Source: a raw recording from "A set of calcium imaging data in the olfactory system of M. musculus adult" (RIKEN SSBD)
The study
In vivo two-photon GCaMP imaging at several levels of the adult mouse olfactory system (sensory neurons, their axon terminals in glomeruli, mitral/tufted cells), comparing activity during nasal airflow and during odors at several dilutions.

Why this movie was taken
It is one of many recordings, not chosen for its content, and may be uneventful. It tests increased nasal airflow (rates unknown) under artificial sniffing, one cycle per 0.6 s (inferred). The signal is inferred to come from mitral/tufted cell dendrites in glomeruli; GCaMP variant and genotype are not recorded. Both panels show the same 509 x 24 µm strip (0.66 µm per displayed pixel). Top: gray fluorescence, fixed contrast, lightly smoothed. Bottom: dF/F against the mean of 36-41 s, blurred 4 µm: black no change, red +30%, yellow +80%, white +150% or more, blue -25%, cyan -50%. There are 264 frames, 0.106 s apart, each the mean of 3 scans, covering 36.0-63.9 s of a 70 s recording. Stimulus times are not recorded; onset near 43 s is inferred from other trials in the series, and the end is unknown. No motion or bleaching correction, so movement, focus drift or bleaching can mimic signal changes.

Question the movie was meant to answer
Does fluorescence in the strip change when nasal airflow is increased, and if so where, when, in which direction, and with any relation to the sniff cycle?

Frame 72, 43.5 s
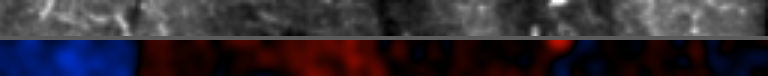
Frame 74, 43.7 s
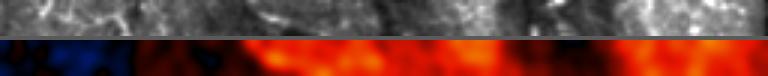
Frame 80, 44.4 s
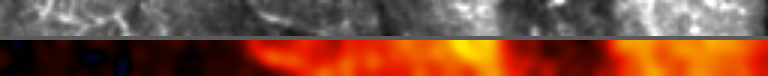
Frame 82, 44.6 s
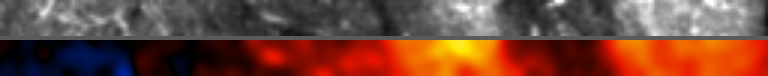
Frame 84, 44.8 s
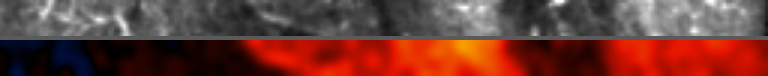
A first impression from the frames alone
Increased airflow presumably recruits some putative glomeruli abruptly, with sharp borders and a lead in the dim middle tissue. Seen: the dim middle tissue rises first at 43.5 s, while the branched dendrites are in a deep trough. By 43.7 s three zones are about 33-36% above baseline, while the tissue beside the branched dendrites stays nearly flat and the narrow gap rises only weakly. Known: many olfactory sensory neurons respond to pressure as well as odor. Inference: stronger flow recruits only some glomeruli, the first of them one or two frames ahead. Traces of odor in the air, or a valve artifact in odor delivery, are not excluded. Stimulus time is inferred, so causation is not proven.

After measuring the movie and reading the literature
One airflow-activated patch leads, as in every sniff
When nasal airflow probably increased, three patches of a mouse's smell centre brightened within a third of a second, led by the patch that had already been peaking first in the sniffs before, while a fourth sniff-locked patch briefly dimmed.

Missing tests come first: there is no flow trace, filtered-air control, calcium-independent channel or second movie. The cause of this event is inferred, and everything below concerns one event in one strip.

Mouse olfactory bulb glomeruli respond to moving air as well as odor, each tending to be active at its own moment in the sniff. The first reader's observation holds. In decoded dF/F the dim middle zone is +8% at 43.53 s, when the brighter neuropil and far patch are +2% and +1%; at 43.74 s all three are +33 to +37%. At half-rise the middle zone leads the far patch by 0.09 s and the neuropil by 0.12 s, about one frame; the other two are not separable, and at 10% of peak no lead is resolved. Edges are 16-17 um wide. Image shift stays within 0.35 pixel and saturation is negligible.

Two parts of the reading need changing. First, these zones are not newly recruited: all three already oscillate at about 1.67 Hz. The middle zone already peaked first. The order middle, far, neuropil appears in 6 of 6 two-cycle windows before onset and 8 of 8 afterwards, though only 8 of 11 single cycles before onset. Average lags before onset, 0.06 and 0.12 s, resemble the onset lags, and phase correlates with half-rise time within each zone (r=0.68-0.83), although neighbouring bins are not independent. The lead thus looks like a standing property of the zone. It may be a faster rise rather than an earlier start, since the middle zone also rises fastest.

Second, the branched dendrites are not an inert comparison. They have the strongest baseline rhythm. At onset their cycle mean falls to -5.0%, outside the baseline range, and two peaks lie below all 12 baseline peaks, the second only just. Against a special effect, cycles of equally small amplitude occur later. Inhibition from neighbours would fit, but so would reduced input. Their early phase with opposite response means phase does not predict sign. Flat tissue and gap may carry scattered light.

Trace odor, more ambient odor, or a valve transient remain possible causes, as most of the response fades in about 3 s.

The probable source, Iwata et al. 2017, could not be opened; the nearest paper opened reports that it found airflow responses in about half of glomeruli at axons and 80% at mitral dendrites. Clean air can excite or suppress tufted cells. What may be new is only the comparison of step timing with earlier sniff phase, in three zones. This is a new case of a known kind, worth testing across the series with unaveraged scans.

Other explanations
1. Trace odor in the air stream, or greater delivery of ambient odor at higher flow (about 30%). For: strong onset, 2-3 s adaptation, subset of zones. Against: nothing decisive; baseline sniff-locking could be ambient odor too. The movie cannot separate these.
2. Valve transient, then a smaller true flow response (about 30%, compatible with the main reading). For: the large part lasts about 3 s, and C is back near baseline at 50-55 s. Against: nothing decisive without a flow trace.
3. Motion or focus change (2%). Against: shift at most 0.35 px and opposite signs in different zones.
4. C rises faster rather than starts earlier (35%, partly the same as the main reading). For: C has the shortest rise, and the 10% crossing does not resolve a lead. Against: C leads at 20% and 50% of peak and after sniff subtraction.
5. A's fall as an ordinary trough or fluctuation (20%). For: frame 72 is near an expected trough (model -6%); reduced cycles of similar size occur later, and one baseline peak is only 2.4%. Against: cycle mean outside baseline, two successive peaks below all 12 baseline peaks.
6. Gap and B as true weak responders: gap follows D at r=0.93, B at about 0.6; scattered or out-of-focus light is likely.

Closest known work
Nearest opened: PMC13116878, which cites Iwata 2017 for airflow-driven responses in some glomeruli, with amplitude varying by glomerulus and wider spread at mitral dendrites. Same: selective airflow responses. Differs: slow basal imaging, no flow-step timing.
PMC7378796 (opened): sniff-locking without odor in sensory axons and mitral/tufted cells with GCaMP6f; cites Iwata 2017 on airflow and phase. Differs: no flow step in the passages read.
PMC6597857 (opened): artificial inhalation with two-photon imaging; diverse latencies; clean air excites 22 of 231 tufted cells and inhalation-linked suppression occurs in 21 of 231. Differs: single inhalations, mainly odor.
PMC3027679 (opened): rat mitral/tufted cells under changed nasal flow including deodorized air; a population takes a respiratory pattern when air flows. Differs: electrophysiology, no map of onset.
PMC8059884, PMC6306510 and PMC6325545: abstracts only; timing diversity and sniff effects on odor responses.
Left as new: a direct comparison, in one event and three zones, of flow-step onset timing with preceding sniff phase. Not found in a short search of open papers, and not checked in the source.

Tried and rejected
Gray-panel kymograph used only for orientation: its black level inflates dF/F in dark tissue. Motion, saturation and repeated frames rejected. Lead as a residue of the baseline sniff rejected by subtracting the fitted sniff. A as an inert control rejected. Strict onset order C-E-D rejected: D and E are not resolved. Loss of A's cycle amplitude as special to onset rejected: equally small cycles occur later. Gap and B not treated as separate responders. Slow fall below baseline after 57 s (C -5%, D -5%, E -9%, A -6%, B +2%) not interpreted: bleaching or drift may contribute.
Processing of the raw data: each frame averages 3 scans over 0.106 s, so C's lead is about one frame and depends on interpolation; averaging acts equally on all zones and cannot create an order, but blurs slow and fast rises. The 4 um blur and colour-scale inversion widen borders and correlate neighbouring bins. The excerpt starts at 36 s, so earlier variation in A and earlier bleaching are unseen.

